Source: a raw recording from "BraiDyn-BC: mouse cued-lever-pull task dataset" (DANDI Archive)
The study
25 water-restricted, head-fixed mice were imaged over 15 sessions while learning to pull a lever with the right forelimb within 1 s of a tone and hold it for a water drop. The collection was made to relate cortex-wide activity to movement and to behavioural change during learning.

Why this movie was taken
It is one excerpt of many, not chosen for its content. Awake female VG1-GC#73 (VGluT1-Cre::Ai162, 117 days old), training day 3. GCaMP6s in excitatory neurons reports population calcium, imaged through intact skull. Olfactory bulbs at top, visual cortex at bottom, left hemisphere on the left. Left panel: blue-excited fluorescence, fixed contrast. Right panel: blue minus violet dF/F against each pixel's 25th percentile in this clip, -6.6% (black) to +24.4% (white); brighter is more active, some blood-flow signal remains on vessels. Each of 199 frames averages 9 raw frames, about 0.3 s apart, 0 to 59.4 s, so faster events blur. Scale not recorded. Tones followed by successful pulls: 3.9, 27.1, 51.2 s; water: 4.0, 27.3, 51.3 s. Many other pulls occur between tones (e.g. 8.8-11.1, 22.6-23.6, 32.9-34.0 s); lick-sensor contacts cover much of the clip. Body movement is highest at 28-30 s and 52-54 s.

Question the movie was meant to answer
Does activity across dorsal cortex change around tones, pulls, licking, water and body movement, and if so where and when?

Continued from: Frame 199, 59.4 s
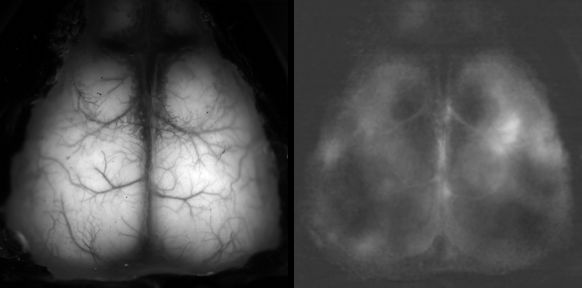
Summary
Excitatory neurons across dorsal cortex work as coupled motor, sensory and midline networks, and GCaMP6s reports their summed calcium. Activity cycled between limb-area troughs (0.0 s) and broad two-sided surges lasting one to a few seconds. Several surges followed a trough with retrosplenial cortex raised relative to limb cortex (3.6, 18.0, 22.2, 36.0, 58.5 s), but others lacked this lead (27.3, 42.0 s). Surges often passed from face, frontal or forelimb cortex to paired areas that are probably hindlimb-trunk cortex, where movement and postural feedback may sustain activity. Medial frontal patches usually stayed relatively low. Visual cortex often fell first (6.6, 41.1, 54.9 s, and on the right at 31.2 s), though not at 20-21 s.

Surges accompanied all three rewarded pulls (4.2, 27.6, 51.6 s). Most others came with or just after listed untoned pulls (19.5, 23.4, 33.3, 37.2, 42.6, 57.0 s), but body-map activity also occurred with neither pull nor lick contact (24.9, 50.4 s). Left forelimb cortex led during untoned pulls at 9.6, 33.0 and 36.6 s and more weakly around 45.0 and 47.4 s, whereas right forelimb cortex led with or just after pulls at 19.5, 23.4, 42.6 and 59.4 s. Delayed blood-volume change may deepen the troughs.

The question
Mostly yes, but with causes unresolved. Activity changes around every tone-pull-water sequence, mainly across motor, limb and somatosensory cortex (4.2, 27.6, 51.6 s). It also changes around untoned pulls: mean cortical signal was about 1% in the second before the 18 pulls after the first and about 6.5% in the second after their onset, more than expected for random times in this clip. The rise is two-sided; left forelimb cortex exceeded the right in only about a third of the 19 pulls. Hindlimb-trunk activity follows listed body movement across the clip (correlation about 0.8 in 2-s averages) and is strongest around its two peaks, though the first maximum, at 30.6 s, came after the movement average fell. The sinus tracks movement equally, so some blood-flow signal may contribute. In another recording of this mouse without pulls, licks or much movement, the hindlimb-trunk maps no longer dominated. Tone, pull and water fall too close together to separate, and only three sequences occur. Licking covers much of the clip, so its contribution is unresolved, but body-map activity at 24.9 and 50.4 s did not need it. Reward is not required. One session cannot show learning.

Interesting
First, medial frontal and probable whisker cortex repeatedly fell together during hindlimb-trunk activity and rose together afterward (26.7, 54.9, 58.2 s). They stayed correlated after cortex-wide activity was removed (about 0.64), and did so in the recording of this mouse without pulls or licks (about 0.7). This could reflect reciprocal coupling and resumed whisking. I am fairly confident of the pattern, but its cause is a guess. Track whiskers on video, then silence either area.

Second, retrosplenial cortex exceeded limb cortex in about ten episodes, and nine ended in a listed pull within a second (the exception, 49.2 s, led to a surge without one). This could mark quiet readiness; self-initiated lever pulls in other mice follow reduced body movement and structured cortex-wide activity (PMC9671502). Confidence is moderate: ten of 19 pulls lacked the lead, and low limb signal contributes to it. Align many pulls to pupil size and movement onset at full frame rate.

Third, right forelimb cortex formed a focus in nearly the same place at 23.4, 42.6 and 59.4 s, with or just after right-limb pulls. The left limb may brace or move with posture. I am confident of the focus, but not of its cause. Track both forelimbs, and compare a calcium-insensitive fluorophore to exclude blood flow.

